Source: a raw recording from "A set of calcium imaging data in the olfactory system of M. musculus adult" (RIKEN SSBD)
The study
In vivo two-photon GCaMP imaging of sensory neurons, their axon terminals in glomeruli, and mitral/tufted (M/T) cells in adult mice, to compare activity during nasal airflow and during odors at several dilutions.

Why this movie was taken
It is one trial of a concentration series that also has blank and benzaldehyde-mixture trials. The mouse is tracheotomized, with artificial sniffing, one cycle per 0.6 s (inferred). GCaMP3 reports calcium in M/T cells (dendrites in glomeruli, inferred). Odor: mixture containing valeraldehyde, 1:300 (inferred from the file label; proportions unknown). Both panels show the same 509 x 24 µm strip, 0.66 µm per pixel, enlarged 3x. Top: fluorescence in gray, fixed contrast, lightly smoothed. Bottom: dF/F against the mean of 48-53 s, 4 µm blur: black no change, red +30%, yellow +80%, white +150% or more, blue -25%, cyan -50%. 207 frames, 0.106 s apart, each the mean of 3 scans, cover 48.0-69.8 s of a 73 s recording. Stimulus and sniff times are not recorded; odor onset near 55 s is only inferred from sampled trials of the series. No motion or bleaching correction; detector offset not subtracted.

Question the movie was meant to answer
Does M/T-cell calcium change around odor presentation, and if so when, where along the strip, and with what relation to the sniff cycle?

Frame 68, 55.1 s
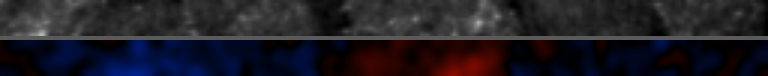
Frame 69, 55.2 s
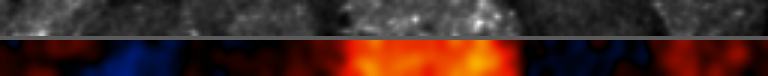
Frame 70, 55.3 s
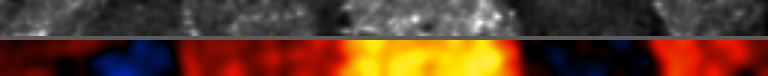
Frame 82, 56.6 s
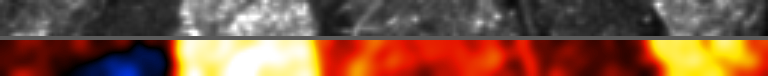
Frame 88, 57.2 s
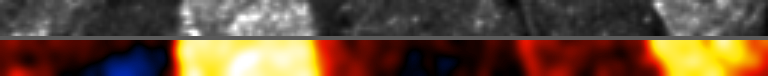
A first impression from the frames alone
One glomerulus is first to fire, goes silent during odor, then fires again for over 7 s as odor probably thins. Seen: the middle glomerulus rises first (55.1-55.2 s), peaks near 115% at 55.6-55.7 s and falls to about 8% below baseline without pulses. It restarts at 62.3 s, reaches about 104% at 64.3 s with sniff-paced pulses, and is still near 55% at 69.8 s. From the notes: in the one 1:8100 trial it kept pulsing through the odor. Inference: this could be the most sensitive input, active only within a window of concentration, so that it fires on the way up and again on the way down. Depolarization block or adaptation of its sensory axons, or dose-dependent inhibition, could make that window. Its second response would then report falling concentration rather than simple odor offset.

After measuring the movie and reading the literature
Sensitive glomerulus falls silent in strong odor, then rebounds
In one mouse, the spot in the brain's smell center that reacted first to an odor mixture went quiet within about two seconds in both trials with the stronger odor and became active again after the odor apparently ended, a pattern closely matching one already published in mice; the cause was not tested here.

What cannot be tested comes first: there is no sensory-axon recording, drug, odor trace or repeat. All five movies come from one mouse and follow one glomerulus, so the pattern is seen and its cause is inferred.

Each glomerulus gathers axons of one sensory neuron type; its mitral/tufted dendrites carry the output. In the main movie the middle glomerulus does what the first reader described. It peaks near 115% at 55.7 s, then sits below its lowest pre-odor level with its sniff pulses gone, and restarts in one frame across 12 of 12 columns, reaching 104%. All 36 blocks show the three phases, and early and late patterns match (0.90). It leads the two other strongly responding glomeruli in 4 of 4 odor trials, sometimes by less than a frame.

Silence tracks strength. It is present in both 1:300 trials (2 of 4 odor trials), nearly complete at benzaldehyde mix 1:900 and absent at valeraldehyde mix 1:8100; the blank is flat. A second rise occurs in 4 of 4 odor trials, weakly at benzaldehyde mix 1:300.

The silence closely matches Conway and colleagues, who saw the most sensitive mouse glomerulus adapt below baseline in strong odor and rebound afterward, also in sensory axons and despite GABA-B/D2 antagonists, and modeled depolarization block (PMC11633753). That is my preferred reading, at about even odds. Inhibition stays a serious rival: another region loses airflow pulses during odor in 4 of 4 trials, and inhibition can model rise-then-fall dose curves (PMC11908152).

The idea that the second response reports falling concentration is weaker. A neighbor's lingering pulses after benzaldehyde mix 1:300 favor it. But at 1:8100 the glomerulus was active, went quiet for 0.9 s and rose again while two neighbors showed no residual odor. The sniff-timing drift seen at valeraldehyde 1:300 is not seen at benzaldehyde 1:300. Restart time gives no consistent dose rule: by one criterion it is 62.29-62.50 s in three conditions, by another the stronger benzaldehyde dose restarts later (63.56 against 62.50 s) and the stronger valeraldehyde dose earlier (62.39 against 63.03 s).

Frame averaging and the excerpt cannot create seconds-long silence or rebound, and motion is under one display pixel. They do limit onset order and hide the end of the second response.

So the observation holds, the window idea is partly supported, and the main pattern is already in print for other odors. What is left as new is one trial with a second response after a non-silencing dose. The source paper could not be read; its Figure 6 or S6 may show this trial.

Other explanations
1. Concentration window, with the second response reporting falling concentration (first reader's inference). About 20% as the whole account; it overlaps with the best explanation. Needs a concentration trace; cannot be run. For: at Bz 1:300 G2 keeps pulsing after odor (0.75 falling to 0.26), suggesting residual odor, and the middle one climbs as G2 declines. At Val 1:300 sniff-pulse lag drifts from -20 to +17 degrees as the response fades. Against: at Val 1:8100 the glomerulus fell from active to about -0.03 for about 0.9 s, then rose, while G2 and G5 stayed at -0.06 to -0.07 with no sign of residual odor. The phase drift does not generalize: at Bz 1:300 the late lag stays at -75 to -51 degrees. Late amplitude follows opposite dose directions in the two mixtures, though each mixture's doses are not on one scale.

2. Inhibition from other glomeruli or local interneurons, released after odor. About 35%, may coexist. Needs inhibition block; cannot be run. For: below-baseline level; pulse loss in the x 105-170 region in 4 of 4 odor trials, with pulses regained after odor; a published model yields rise-then-fall dose curves through inhibition (PMC11908152). Against: published axon data put the drop upstream of the bulb.

3. Return or boost of ordinary airflow-driven activity. About 10% overall, more plausible for Val 1:8100, where the late lag (+50 to +54 degrees) is close to the pre-odor lag (+62 to +66). Against: blank pulses are 0.05-0.07, late pulses 0.10-0.30.

4. Motion, bleaching, saturation, display. Under 3%.

Probabilities are not exclusive.

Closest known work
Nearest: PMC11633753 (passages opened; Conway et al. 2024). Same: anesthetized mouse, two-photon calcium in mitral/tufted dendrites; the most sensitive glomerulus sustains its response to weak odor and, with strong odor, adapts rapidly to below baseline, has a smaller peak, and rebounds after odor. Also shown in sensory axons; adaptation unaffected by GABA-B/D2 antagonists; modeled as depolarization block. Differs: ethyl tiglate and hexyl acetate, not these mixtures; rebound delay rises with strength, whereas here it agrees for one mixture and not the other; their primary glomerulus begins to lag at strong odor, here it still leads at the doses seen. A second response after a weak, non-silencing stimulus was not described in the passages read.

PMC11908152 (passages opened): nearly half of mitral/tufted glomeruli increase then decrease with concentration, more so in sensitive ones, explained by inhibition. Same dose shape; no offset response in the passages read.

PMC3578271 (abstract opening only): juxtaglomerular neurons code odor offset.

Tadres et al. 2022 (fly larva): seen only as a reference in PMC11633753.

Left as new: one trial with a second response after a dose that did not silence the glomerulus.

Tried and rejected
- Motion: at most 0.8 display px in all five movies.
- Onset lead as an effect of response size: lead survives normalization in 4 of 4 trials, but is sub-frame against G5 at the lowest threshold in some.
- My earlier claim of a restart on the same sniff at three conditions: withdrawn as rule-dependent. Relative to the floor it is 62.29-62.50 s in three; relative to baseline plus 4 SD, Bz 1:300 moves to 63.56 s.
- My earlier claim that neighbors do not go silent: narrowed; two other areas lose pulses during or after odor.
- Different dendrites in the two responses: 0.90 correlation in the main movie; at Val 1:8100 only 0.66-0.70, and at Bz 1:300 the late response covers few blocks, so a subset there is possible.
- Averaging and excerpting: each frame is a mean of 3 scans and the excerpt omits the first 48 s and last 3 s. Neither can produce a 5 s silence or a 7 s second response, but averaging limits onset order and the excerpt hides the end of the second response. A single optical strip cannot exclude out-of-focus neuropil.

